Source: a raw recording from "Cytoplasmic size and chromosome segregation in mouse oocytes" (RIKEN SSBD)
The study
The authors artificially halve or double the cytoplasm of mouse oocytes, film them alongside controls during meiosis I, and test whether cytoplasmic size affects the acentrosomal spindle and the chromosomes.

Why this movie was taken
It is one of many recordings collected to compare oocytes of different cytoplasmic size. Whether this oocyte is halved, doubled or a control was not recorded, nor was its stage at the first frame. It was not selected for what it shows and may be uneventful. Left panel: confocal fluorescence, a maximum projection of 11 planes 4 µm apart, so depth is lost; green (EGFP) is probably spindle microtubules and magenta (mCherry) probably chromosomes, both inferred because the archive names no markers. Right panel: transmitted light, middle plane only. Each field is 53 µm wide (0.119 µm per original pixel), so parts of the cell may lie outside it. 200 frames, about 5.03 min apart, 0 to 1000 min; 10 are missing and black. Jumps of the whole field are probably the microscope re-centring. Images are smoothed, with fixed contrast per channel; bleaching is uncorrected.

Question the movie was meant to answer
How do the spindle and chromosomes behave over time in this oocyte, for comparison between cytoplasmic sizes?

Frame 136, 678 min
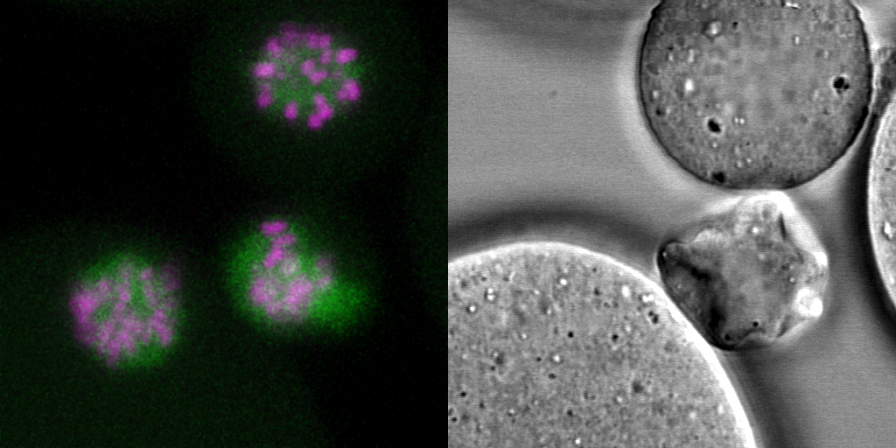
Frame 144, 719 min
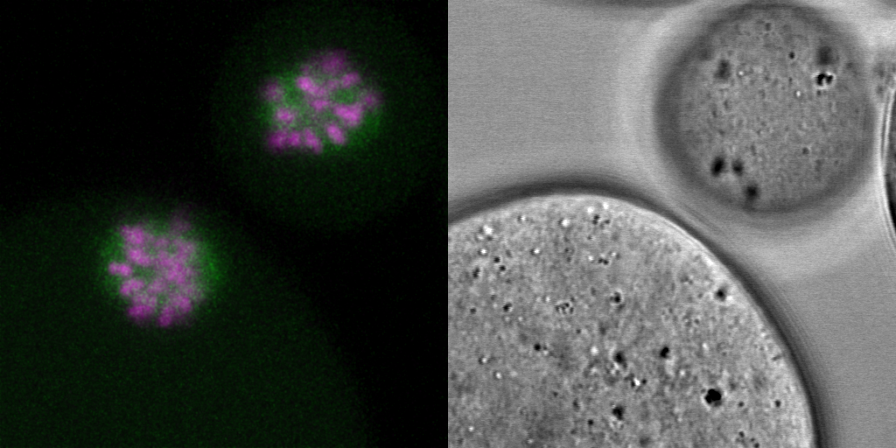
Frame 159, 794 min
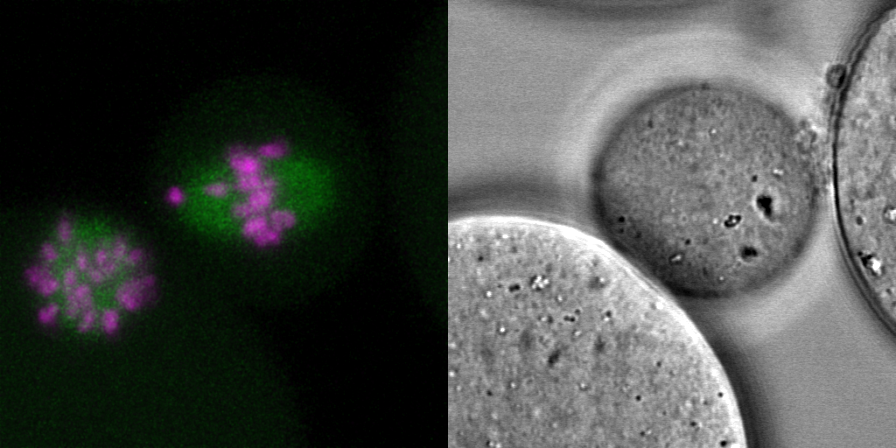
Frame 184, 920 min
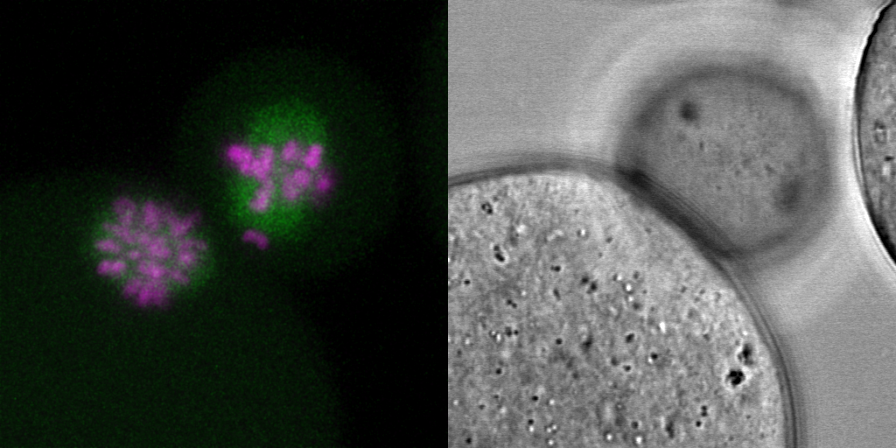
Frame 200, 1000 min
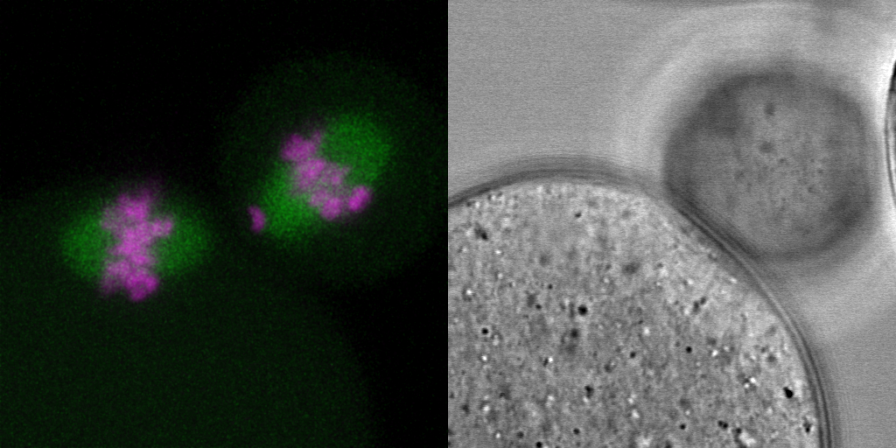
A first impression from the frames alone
A large polar body holds a meiosis II-like spindle for hours with a two-lobed chromosome persistently beyond one pole. Seen: a bipolar spindle with an irregular plate persists to the end. A small chromosome lies at or beyond the same side in most sampled frames from 739 to 1000 min, although tilt hides its exact position in some. Close up it is often two-lobed (824, 920, 940, 970, 1000 min), which fits paired sisters better than one chromatid. Neither it nor the plate undergoes anaphase. Known: polar bodies usually receive little cytoplasm and often degenerate; eggs arrest at metaphase II through Emi2. Inference: this body, about 26 µm across, may have inherited enough cytoplasm for spindle assembly and arrest but not reliable congression. The chromosome may lack chromokinesin force or productive attachment, or may lie off the spindle altogether.

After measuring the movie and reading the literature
A polar body's chromosome stuck at the pole
In one small cell that a mouse egg discarded at its first division, a division spindle formed and lasted about four and a half hours, and one small chromosome-sized body stayed at one tip of it throughout instead of joining the others in the middle.

The cause cannot be tested here: there are no kinetochore labels, z-stacks or protein levels, and this is one cell. What follows is one of one polar body.

When a mouse oocyte completes its first division it discards half of its chromosome pairs in a polar body. Here a neighbouring oocyte divides at about 417-427 min, and its polar body remains round and intact. From about 729 to 1000 min it holds a bipolar spindle with an irregular plate and shows no anaphase.

One chromosome-sized body does not join the plate. It was tracked at the same pole in 52 of 53 readable frames, and in the other the script chose the wrong pole. Its median distance from the spindle centre is 8.8 µm, 0.93 of the half-length. No other chromosome passed 6 µm in 52 frames. In the main egg the maximum was 6.1 µm in 42 side-on frames. In two other eggs, 0 of 56 and 3 of 51 frames passed 0.77 of half-length, the three being near end-on views.

It is one object. The projected spindle swung through about 147 degrees and the body stayed within 18 degrees of the axis. Projection hides depth and foreshortens distances, so it could make an off-pole object look closer in, but a chance overlay would not turn with the spindle. Distances are therefore minima, and attachment is not shown: a chromosome wedged between pole and cell edge would turn with the cell as well.

Its area and integrated signal resemble those of 13 isolated chromosomes of this body (ratio of median signals 1.15), which favours a sister pair over one chromatid. Against this, two maxima were resolved in only 26 of 50 frames, and the signal falls to about half in the lowest tenth. An outlier was also present at about 593-653 min, but continuity is lost while the spindle is end-on or not bipolar.

The best reading is an uncorrected attachment to one pole. In normal eggs, chromosomes near the poles early in meiosis II have both sisters attached to one pole and then move to the equator (PMC6680117). That is the nearest paper opened; what is left as new is the duration and the setting, in one cell. Whether limited cytoplasm caused it is untested, as is the cause of arrest; the main egg stays in metaphase without such a chromosome.

None of three other movies repeats it; their polar bodies shrivel, are disorganised or leave the field, so they do not test it. The source abstract does not mention it, and the full paper could not be read.

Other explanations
1. Chromosome trapped between pole and cortex without attachment: about 0.2. The stray is 10-11 µm from the centre of a cell of radius about 13 µm; co-rotation of the whole cell would look the same. Not excluded.
2. Single chromatid, which cannot biorient: about 0.15. It predicts half the signal; the median ratio to isolated components is 1.15, but those are 13 picked for isolation, depth is sampled every 4 µm and the lower decile of the stray is about half.
3. Debris, or chromatin of another cell overlaid in projection: under 0.05.
4. Several chromosomes taking turns at the pole: under 0.05 for frames 146-200, since it is at the pole in 52 of 53 frames and nothing else passed 6 µm in 52 of 52. Open before 146.
5. Arrest cause: ordinary cytostatic arrest or a checkpoint signal from the stray. The main egg, with no polar chromosome in 42 side-on frames, is also in metaphase to the end, so a stray is not needed for it. Not distinguished.
6. Light damage or overexpressed markers: not tested.

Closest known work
Nearest: PMC6680117 (opened). Mouse eggs in 3D: most chromosomes move 6-7 µm and a few up to 15 µm from the centre in prometaphase II, pole-near ones are syntelic, then they biorient; at metaphase the maximum distance from the equator is 1.9 +/- 0.6 µm. Same: single chromosomes near a pole in meiosis II. Differs: transient, and in the egg; it calls the polar body 'deteriorating'. Left as new: duration (about 270 min) and setting (an intact polar body), in one cell.
PMC7253481 (opened): chromosomes fall off the microtubule mass in Ndc80-deleted oocytes in meiosis I, and a misaligned chromatid in an aneuploid metaphase II egg with raised Prc1. Differs: manipulated oocytes, not a polar body.
PMC8962687 (opened): large polar bodies (over one third of oocyte diameter) in 21.67% of controls. Passages read do not describe their spindles.
PMC1794241 (opened): Emi2 and metaphase II arrest; mouse eggs with dominant-negative Bub1 or Mad2 still arrest.
PMC3179692 (opened): calls polar bodies designed for apoptosis.
PMC8448345 and PMC12457643 (opened): nothing on polar-body spindles in passages read.

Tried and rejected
Overlay or debris: made unlikely by co-rotation and position. Several chromosomes visiting: rejected for 146-200. A pole that always faces our oocyte: rejected. Persistent two lobes: only 26 of 50 frames, so weakened. First control for chromosome size gave no isolated components in the main egg; the body's own were used. Three frames of 2014_4_2_L35 passed the polar threshold; by eye they are near end-on rosettes. Egg diameter: fits scattered from 47 to 64 µm and concern the main egg, not the body's sister; not used, so 'large polar body' relative to its own egg is not measured. Chromosomes of the body were not counted, as they overlap. Ten searches found no report in polar bodies, in open abstracts only.

